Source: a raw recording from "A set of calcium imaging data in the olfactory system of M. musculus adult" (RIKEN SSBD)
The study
In vivo two-photon GCaMP imaging at several levels of the adult mouse olfactory system, comparing activity under different nasal airflow (natural breathing, artificial sniffing, continuous flow) and odors at several dilutions.

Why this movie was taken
It is one recording of many, not chosen for what it shows: olfactory bulb, mitral/tufted cells (dendrites in glomeruli, inferred), valeraldehyde 1:100000, continuous airflow instead of sniff pulses (odor and airflow inferred from file labels; the odor may be pulsed). A companion recording uses periodic airflow. GCaMP variant and genotype are not given. Both panels show the same 509 x 24 µm strip, 0.66 µm per displayed pixel. Top: gray fluorescence, lightly smoothed. Bottom: dF/F against the mean of 41-46 s, blurred: black no change, red +30%, yellow +80%, white +150% or more, blue -25%, cyan -50%. 188 frames, 0.106 s apart, each the mean of 3 scans, cover 41.0-60.8 s of a 315 s recording. Stimulus times are not recorded; the first of six presentations is presumed to start at about 48 s, inferred from other trials. No breathing trace; no motion or bleaching correction.

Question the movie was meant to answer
Does fluorescence in the strip change around the presumed odor time under continuous airflow, and if so where, when and in which direction?

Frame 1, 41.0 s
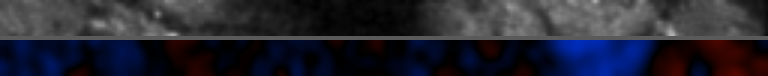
The strip crosses the glomerular layer of the olfactory bulb, where sensory axons carrying the same odorant receptor converge on a glomerulus and release glutamate onto the apical tufts of its mitral and tufted cells. GCaMP in those tufts (inferred) brightens as calcium enters during synaptic drive and spiking, while periglomerular and other interneurons can restrain both tufts and axon terminals. The textured bright domains are probably neuropil of several glomeruli; the dim stretch between them may be a vessel, or tissue with little labelled dendrite.

Normally each sniff delivers odor in a pulse and paces this circuit; in other work, airflow alone can also drive sensory neurons mechanically. Here steady flow should remove most of that pacing, as in rats, where continuous nasal airflow imposed no slow rhythm on the bulb (PMC3027679). The recording then tests how dilute valeraldehyde changes tuft calcium without it.

Odor is presumably still about 7 s away, yet the tufts are not all at one level. One domain roughly 70 µm wide, a plausible single glomerulus, sits about 13–15% below its own 41–46 s average, while its neighbour nearer the strip's end is a few percent above. Since that average includes the coming seconds, the low domain is probably in a trough of spontaneous activity rather than inhibited by odor. Elsewhere deviations are small and patchy, close to noise.

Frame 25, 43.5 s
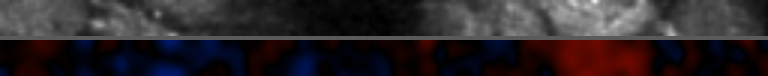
The tufts of one glomerulus are active spontaneously, well before the presumed odor. From its trough at 41.0 s the whole domain rises to about 25% above its average by 41.4 s, drops to about −8% by 42.0 s, then flickers by up to about 10% before reaching about +12% at 43.5 s. This supports the earlier reading of the trough as ongoing fluctuation.

The glomerulus rises and falls as a unit and stops at its border, as expected if its sister mitral/tufted cells share input. In other work, external tufted cell bursts, gap junctions and glutamate spillover synchronize such tufts. Sensory or airflow-driven input could also be the source, although in rats most spontaneous bulb firing survived a block of the olfactory nerve (PMC3166066). Tissue motion is a poor explanation, because the texture moves by less than half a micrometre and the neighbours mostly do not follow, although the adjoining domain brightens by about 13% at 43.1 s. Any odor response here must therefore exceed these swings or outlast them.

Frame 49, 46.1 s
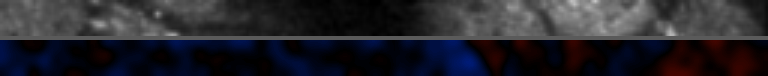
The spontaneous activity is not confined to one glomerulus: neighbouring tufts fluctuate too, mostly at different times. At 43.8 s the first glomerulus drops to about 11% below average, and at 44.0–44.1 s it is still at −6 or −7% while the adjoining domain toward the dim stretch reaches about +9%. That neighbour fades and dips to about −10% by 45.4 s. The domain bordering the dim stretch rises about 10% at 45.6 s, then falls to −8% by 46.0 s, just as the first glomerulus briefly reaches +12%.

Such staggered timing suggests that each glomerulus has its own source of bursts, probably local external tufted cells or receptor-specific sensory input, rather than one drive shared by all. The opposite swings at 44.0 s could reflect interglomerular inhibition, but the two glomeruli show no consistent opposition over these five seconds, and all of these swings are only a little above noise. The tissue hardly moves, so the changes are not explained by motion.

No domain holds its change, so the tufts enter the presumed odor period near baseline, with brief, local fluctuations.

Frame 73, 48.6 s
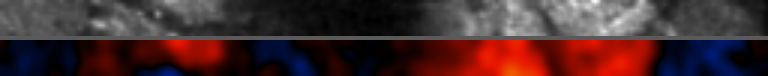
Several glomeruli now receive excitatory drive together, at the time odor is presumed to arrive. Until 48.2 s the tufts keep fluctuating separately: the domain bordering the dim stretch holds about +11% from 47.0 to 47.4 s and falls back, while the first glomerulus sinks to about −17% at 47.7–47.8 s, a little deeper than at 41.0 s. By 48.6 s its neighbour has gone from slightly below average to about +31% in one step, the first glomerulus is at +23%, a smaller domain across the dim stretch at +20% and the domain bordering that stretch at +13%.

This shared rise, reaching tufts more than 250 µm apart, differs from the earlier separate fluctuations and suggests common sensory input, probably valeraldehyde opening glutamate release from several receptor types' axons. The neighbour is furthest along, as if its input starts first or is strongest. The end domain is slightly low, about −5%, consistent with receptor selectivity and arguing against a general focus shift; its dip is too small to call inhibition. An airflow change at valve switching, or coincident spontaneous bursts, remains possible until the rise persists or repeats.

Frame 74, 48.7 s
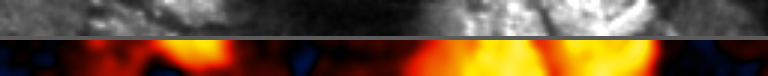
The tufts are now being driven far harder than in any spontaneous event so far. In a single 0.1 s step the first glomerulus goes from about +23% to +80%, its neighbour from +31% to +86%, and the smaller domain across the dim stretch from +20% to +62%: roughly a threefold gain. Such a steep, simultaneous gain suggests synchronized glutamate release from several receptor types' axons, with spikes, NMDA receptors and external tufted cells probably amplifying calcium entry. Coincident spontaneous bursts are now unlikely; valeraldehyde fits best, though an airflow transient at valve switching is not excluded.

A seam of weaker rise, about +45%, separates the first glomerulus from its neighbour and is probably the periglomerular border with few labelled tufts. The domain bordering the dim stretch joins in at about +50%, behind the neighbour it adjoins, so it may be a separate glomerulus with slightly later input. The textured tissue beyond the smaller domain has only begun to rise, to about +16%. The end domain is back at baseline, so its tufts show neither clear excitation nor sustained inhibition, and the response remains glomerulus-selective.

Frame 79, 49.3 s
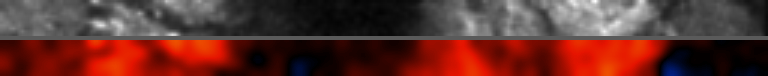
The glomerular drive peaks and then largely stops, so this is a brief burst rather than a plateau. The first glomerulus reaches about +108%, and its neighbour, the domain bordering the dim stretch and the smaller domain across it about +90–97%, all at 48.8–48.9 s; by 49.2 s they have fallen together to +24–32%. So steep a drop means tuft calcium entry fell sharply, leaving clearance and GCaMP unbinding to shape the decay.

If odor and airflow are still continuous, the circuit probably ended the burst itself: periglomerular GABA can inhibit tufts and sensory terminals, and depleted release would add to this. A short odor pulse or an airflow transient would look similar; a repeat would help separate these. At 49.3 s the glomeruli part company: the neighbour keeps falling to about +16%, the first glomerulus holds +32%, and the smaller domain turns up to +33%. The neighbour's input or recovery therefore differs.

Textured tissue beside the smaller domain peaks later and lower, at about +39%, dips to +21%, and is rising again at +31%, so weaker input reaches it too. The uniform far-end domain rises about 10–13% at 48.9 and 49.2–49.3 s, and the end domain about 15% near 49.0 s; both are slightly beyond their earlier range, so weak drive is likely. No domain shows sustained suppression.

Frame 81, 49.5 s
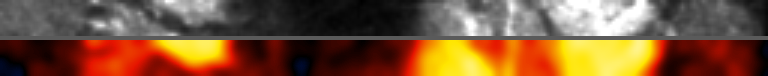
Most of the same glomeruli are driven a second time, about 0.8 s after the first burst began, so the response is now repetitive, but one glomerulus answers far more weakly. In 0.2 s the first glomerulus climbs from about +32% to +97%, the domain bordering the dim stretch from +25% to +80%, and the smaller domain across that stretch from +33% to +84%. The neighbour between the first two stays at +16% until 49.4 s and reaches only about +47% at 49.5 s, half its first response and late. Its boundary with the domain bordering the dim stretch now shows as a sharp diagonal, so these are probably two separate glomeruli.

A single valve transient now fits less well. In the fully responding glomeruli, so rapid a recovery argues that the first burst did not end through deep transmitter depletion or lasting terminal inhibition. In the neighbour, which fired first and fell furthest, depletion, receptor adaptation or local periglomerular inhibition could still be holding the tufts back. A second odor pulse, an airflow fluctuation or external tufted cell bursting could supply the repeat.

A thin vertical process within the neighbour brightens more than the tufts around it, perhaps a dendrite recruited more strongly. The textured tissue reaches about +38% at 49.4 s after its dip, following this burst weakly. The end domain gains only about 10%.

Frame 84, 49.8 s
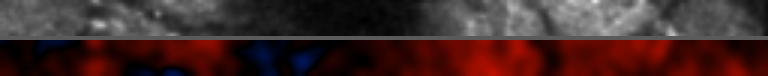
The second burst switches off in all the responding glomeruli together, and more completely than the first. From about +97% at 49.5 s the first glomerulus falls to +76%, +40% and +12% over the next three frames; the domain bordering the dim stretch and the smaller domain across it follow closely, to +11–13% by 49.8 s. The neighbour peaks one step later, at about +58% at 49.6 s, then joins the fall to +16%. The fall stays steep close to baseline instead of tailing off, so tuft calcium entry has probably nearly stopped; periglomerular inhibition could help, and GCaMP's cooperative calcium binding would sharpen the drop.

Nearly shared onset and offset, with peaks about 0.6 s apart, favour a common pulsed drive over independent glomerular bursters. Residual breathing is a weak candidate, because no regular rhythm paced these tufts before odor. In the companion recording with one artificial sniff per 0.6 s, the same domains also answer with two bursts nearly 0.6 s apart and the neighbour's second is again about half its first. The doublet may therefore reflect how odor or airflow was delivered, and the neighbour's weakening is probably its own property.

The textured tissue also drops, from about +34% to +7%. No responding domain undershoots. The end domain only flickers.

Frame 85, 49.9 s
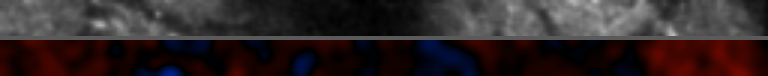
The strongly driven tufts have now cleared almost all the calcium from the second burst. The first glomerulus and its neighbour fall from about +12–16% to within 2% of baseline in one 0.1 s step, and the smaller domain across the dim stretch also settles near zero. Between the two bursts these tufts stayed at about +16–33%, so this pause is deeper. Drive has probably lapsed fully rather than merely weakened, with calcium extrusion and GCaMP unbinding finishing the decay.

The domain bordering the dim stretch is about 3% below average, well within its fluctuation before odor, so inhibition after the burst is not shown.

The end domain does not follow the shutdown. Its tufts hold about +9%, leaving them among the most active here, perhaps through weak independent input, though still within their earlier range. If the drive is rhythmic at about 0.6 s, the large glomeruli should rise again almost immediately.

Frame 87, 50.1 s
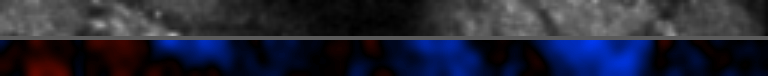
The responding tufts have now begun to fall below their pre-odor average, an undershoot absent when the second burst ended. The first glomerulus drops from baseline to about −8% at 50.0 s and −16% at 50.1 s, while the smaller domain across the dim stretch and the domain bordering that stretch reach about −10%. Because the average includes spontaneous activity, this probably reflects loss of tonic calcium entry, through a lull in sensory drive, periglomerular GABA or the tufts' own afterhyperpolarization. The first glomerulus reached similar troughs before odor, so odor-specific inhibition is not shown there, but the smaller domain had not been this low.

The neighbour stays near baseline, so glomeruli that burst together now differ in their recovery. The end domain loses its small elevation without a clear dip, and the textured tissue flickers up about 10%, barely beyond its earlier range.

The rise I predicted has not come: a 0.6 s rhythm would peak about now, which weakens a regular pacemaker, though a slower or irregular rhythm remains possible.

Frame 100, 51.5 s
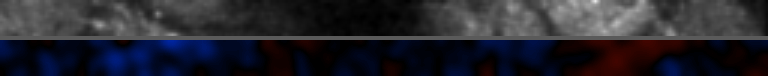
The responding glomeruli enter a quiet phase rather than bursting again. No third burst comes in over a second, so a continuing 0.6 s rhythm is ruled out. The domain bordering the dim stretch reaches about −15% and the neighbour about −10% at 50.3 s, making the neighbour's separate recovery only a short lag. The smaller domain across the dim stretch stays at −8 to −14% until 50.8 s, deeper than any of its pre-odor dips. The first glomerulus falls to −19% at 50.2 s, partly recovers to −6% by 50.5 s, sinks again to −19% at 51.2 s, then returns to about +4% by 51.5 s.

The first glomerulus goes barely lower than before odor, but the dip is more prolonged and shared across domains. Ended odor input, receptor adaptation or sustained periglomerular inhibition could each lower tonic calcium entry.

Meanwhile the end domain rises to about +10% at 50.6 s, then fades. Its tufts may be briefly released from lateral inhibition, but the rise is no larger than before odor and independent spontaneous input is at least as plausible.

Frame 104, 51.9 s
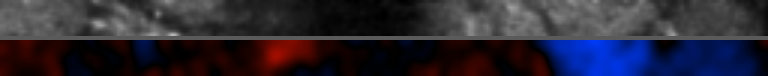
The tufts have returned to fluctuating glomerulus by glomerulus, so the shared quiet phase is breaking up rather than giving way to a third burst. The first glomerulus leaves its return to average, falling from about +4% at 51.5–51.6 s to −6% at 51.7 s and −19% at 51.9 s, as deep as its earlier troughs. The fall fills the domain and stops sharply at the neighbour, which instead recovers from about −9% to +3–5%. Sister tufts in one glomerulus have therefore probably lost tonic drive together, through a local lull or periglomerular inhibition; bulb-wide suppression or a focus shift fits poorly.

The end domain reaches about +9% at 51.6 s, then declines alongside the first glomerulus to about −8%. That parallel could reflect weak coupling, or chance. Beside the dim stretch, a small patch climbs to about +12%, with a spot near +20%, at 51.9 s, but its dim baseline exaggerates noise, so this does not establish new excitation.

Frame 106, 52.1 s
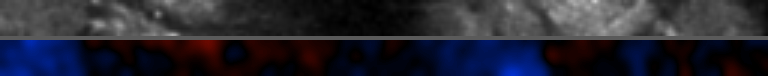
The first glomerulus and its neighbour trade places, extending the return to separate fluctuations. The first glomerulus is still at about −14% at 52.0 s, then regains tuft calcium in one 0.1 s step, reaching baseline. So fast a recovery suggests renewed synaptic drive or spiking rather than slow release from inhibition. Meanwhile the neighbour slides from slightly positive at 51.9 s to about −11%, with the reversal lying at their shared border and the texture in place, so a common focus shift or bulb-wide state change fits poorly.

Lateral inhibition through periglomerular or short-axon cells could link the two, but the neighbour starts falling before the first glomerulus has recovered, so unrelated lapses in drive are as likely.

The end domain returns near baseline, while the uniform domain at the opposite end of the strip dips to about −11%, only slightly below its earlier range. The small patch beside the dim stretch fades to about +4%, so its rise was not lasting excitation.

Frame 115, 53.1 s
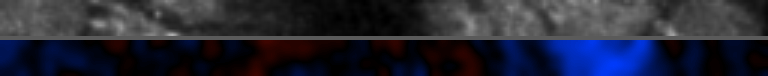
The first glomerulus loses its tonic drive again, this time gradually. Its tufts slip from baseline at 52.1 s to about −9% by 52.3 s, creep back to −2% at 52.6 s, then sink through −12% at 52.9 s to −20% at 53.1 s. The dip fills the domain and stops at its borders while the texture stays in place, so sister tufts are probably falling quiet together rather than moving out of focus.

Its troughs keep bottoming out near −17 to −20%, before and after odor. That suggests a floor where tuft spiking has nearly ceased and only resting calcium remains, which needs no odor-specific inhibition.

The neighbour meanwhile returns to about −1% at 52.3 s and then drifts between −5 and −10% without rising above average, so the trading of places does not repeat and reciprocal inhibition looks less likely. The domain bordering the dim stretch flickers up about 6% at 52.8 s, within its spontaneous range. No shared burst returns.

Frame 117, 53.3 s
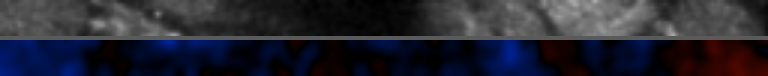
The first glomerulus leaves its trough almost as quickly as it did at 52.1 s, which again suggests renewed synaptic drive or spiking in its tufts. They climb from about −20% at 53.1 s to −13% at 53.2 s and −2% at 53.3 s, without overshooting. That return from the same low level fits the floor I proposed, though it does not prove it.

The end domain rises about 10% at 53.2 s while the first glomerulus is still low, and has halved by 53.3 s. It also rose during the quiet phase near 50.6 s, so release from lateral inhibition is possible. However, the rise is no larger than its pre-odor flickers, and independent drive explains it at least as well.

The domain bordering the dim stretch flickers to about +9% for one frame, while the neighbour and the uniform far-end domain sit near −8%. With no shared direction, this is spontaneous fluctuation rather than a new odor burst.

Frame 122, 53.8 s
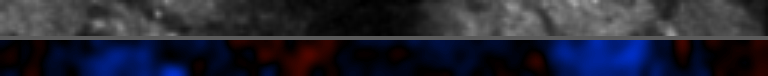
The first glomerulus makes a brief rise of its own, then falls quiet again. Its tufts pass average at 53.4 s, peak at about +12% at 53.5 s, then drop to about +2%, −9% and −13% over the next three frames. The rise and fall fill the domain and respect its borders, so sister tufts were probably driven together by an external tufted cell burst or a short volley of sensory input. It is about half the size of the pre-odor event at 41.4 s and a ninth of the odor-time peaks.

The neighbour is low, about −13% at 53.4 s, as this rise builds, and nears baseline as it ends. That opposition recalls 44.0 s, so reciprocal inhibition remains possible, but the neighbour was already low beforehand.

The end domain's elevation fades without a matching burst, and the smaller domain across the dim stretch stays slightly low, so no shared odor drive has returned.

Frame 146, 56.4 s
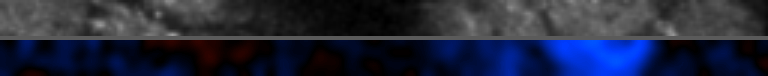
The first glomerulus slowly regains its tonic drive, then loses it more completely than at any earlier moment. Its tufts dip to about −19% at 53.9 s, climb unevenly to just above average at 55.4–55.5 s, slip to −10% at 55.7 s and return to about +3% at 56.0 s. By 56.4 s the whole domain has dropped to about −24%. This trough is somewhat deeper than the −17 to −20% I proposed as a floor, so the earlier troughs probably still contained some spiking or tonic calcium entry.

The fall stops at the domain's borders and its texture stays in place, favouring a shared lapse in input or local periglomerular inhibition over a focus shift. Bleaching is too slow to explain it. Because the tufts had just returned to average, it is not continuous suppression since the odor.

The end domain flickers up by about 6–9% between 55.1 and 55.9 s, then settles near baseline as the first glomerulus falls. The neighbour falls with it, from about +9% at 56.0 s to −10% at 56.4 s. Neither gives a sign of reciprocal inhibition, and no shared burst returns.

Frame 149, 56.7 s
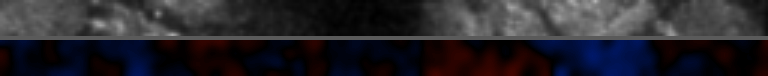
The first glomerulus regains only part of its tonic drive. It climbs from about −24% to −11% in one 0.1 s step, stalls near −13%, and ends at about −7%. A jump followed by a plateau suggests a brief volley of input or a few spikes in its tufts, rather than a smooth, slow release from inhibition or the full recovery seen at 53.3 s.

The neighbour stays low, at −13 to −5%, until 56.6 s. One frame later its tufts and the domain bordering the dim stretch edge just above average, to about +3–4%, stopping at the first glomerulus's border. Separate drive would explain the border, but a change this small is close to noise and one frame cannot show that it lasts.

The end domain flickers to about +5% at 56.6 s and fades. These small, staggered changes resemble pre-odor activity, not a renewed odor burst.

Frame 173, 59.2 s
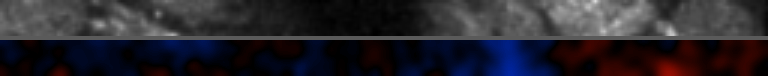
The tufts keep fluctuating by glomerulus, about 9–11 s after the presumed odor onset, with no return of the shared burst. The first glomerulus rises to about +6% at 57.1 s while the domain bordering the dim stretch swings to −11%. It then falls to −16% at 57.7 s, touches average at 57.9 s and sinks again to −14% by 58.3 s. At 59.2 s the first glomerulus is again slightly up, about +4%, with its neighbour at −10%.

A few such oppositions do not make lateral inhibition more likely: both glomeruli are low together from 58.3 to 58.6 s, and since the quiet phase their levels have been essentially uncorrelated. In other work, strong lateral inhibition between glomeruli is scarce (PMC6367436), so separate fluctuating drives remain the simpler reading.

The end domain's tufts rise to about +5–7% at 57.8–58.0 s, within their usual range. At 59.2 s both it and the first glomerulus are slightly raised, strongest at a small bright structure between them (about +12%), perhaps a dendrite belonging to one of them. The uniform far-end domain dips about 8–9% at 58.8 s, then recovers, so it shows no sustained suppression.

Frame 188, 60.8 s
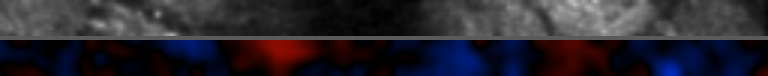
The first glomerulus repeatedly loses and regains tonic drive. Its tufts dip to about −14% at 59.6 s, −15% at 60.0 s and −16% at 60.5 s, returning to about −3% and +1% between these troughs and to +3–4% by 60.7–60.8 s. Fast returns across the domain, with texture in place, again suggest renewed synaptic drive.

The end domain climbs to about +11% at 59.4 s, stays a few percent up while the first glomerulus dips and recovers, then slips to −4%. It does not mirror the individual troughs, and over the whole record it is no higher during them than otherwise, so release from lateral inhibition is not supported. The small bright structure follows the end domain, so it probably belongs to those tufts.

The patch beside the dim stretch rises about 8–12% over the last two frames, but its weak fluorescence makes noise likely.

The two bursts at 48.6–49.8 s remain the only strong shared excitation. They fit odor onset, but one trial without a stimulus record cannot exclude airflow. No continuous suppression follows, although the first glomerulus averages about 7% below its reference afterward and dips more often. It had already drifted to about 4% below in the seconds before odor, so this cannot be assigned to odor.

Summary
Sensory axons drive mitral/tufted cell tufts in each glomerulus, while periglomerular interneurons can restrain them; GCaMP (tuft labelling inferred) reports the resulting calcium. Before the presumed odor, from 41.0 to about 48.2 s, individual glomeruli fluctuated separately, within about −17 to +24%, so tuft activity continued without an evident shared drive or rhythm. At 48.6 s, the first glomerulus, its neighbour, the domain bordering the dim stretch and a smaller domain across that stretch rose together, peaking near +90–108% at 48.8–48.9 s. They fell to about +16–33%, then most burst again to +80–97% at 49.5 s, while the neighbour reached only +58%, slightly later; all cleared by 49.9 s. The shared timing suggests synchronized sensory input, and the fast offsets suggest that drive lapsed or local inhibition cut it off. Most responding tufts then stayed mostly below average until about 51.4 s, probably through reduced tonic drive. Separate fluctuations returned until 60.8 s, with the first glomerulus repeatedly falling and recovering, but the strong shared burst did not recur.

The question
Partly answered. Fluorescence clearly increases around the presumed odor time: from 48.6 to 49.8 s, four domains exceed every pre-odor swing, peaking at about 48.9 and 49.5 s. Textured tissue beside the smaller domain responds at about +39%; the end and uniform far-end domains change by at most about 15%. A decrease follows from 50.0 to about 51.4 s: about 12% on average in the first glomerulus, with troughs of −19%, and 6–8% in the smaller domain and the domain bordering the dim stretch. The first glomerulus had comparable troughs before odor; the shared, prolonged dip is new, but its cause is not shown. Later the first glomerulus averages about 7% below its reference, continuing a drift that began before odor. Without a stimulus or breathing record, one trial cannot separate valeraldehyde from airflow, or prove that flow was continuous during the odor.

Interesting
1. The response comprises two shared bursts about 0.6 s apart, not a plateau, despite presumed steady flow. The companion recording with one sniff per 0.6 s shows sniff-locked activity before odor and also answers with two bursts, nearly 0.6 s apart; here no such rhythm precedes odor. Pulsed delivery, an airflow fluctuation during odor, or external tufted cell–periglomerular rhythm could explain the doublet; residual breathing is less likely. The two peaks are clear; the mechanism is uncertain. Record respiration, airflow and odor concentration, repeat with clean air, then block GABA receptors locally.

2. The neighbour rises first but gives only about 60% of its first peak in the second burst, and the companion recording repeats this weakening. Glomerulus-specific receptor adaptation, depletion or periglomerular inhibition could cause it. I am confident of the difference, not of its source. Image axon terminals and tufts together with paired odor pulses at varied intervals.

3. The first glomerulus often falls to about −15 to −24% and recovers as a unit, sometimes within 0.1–0.2 s. Its sister tufts may share bursts and lapses in tonic input. Neither its neighbour nor the end domain moves consistently opposite to it, so lateral inhibition is not supported here. Test the source with naris closure or glutamate blockers in longer, motion-corrected recordings.

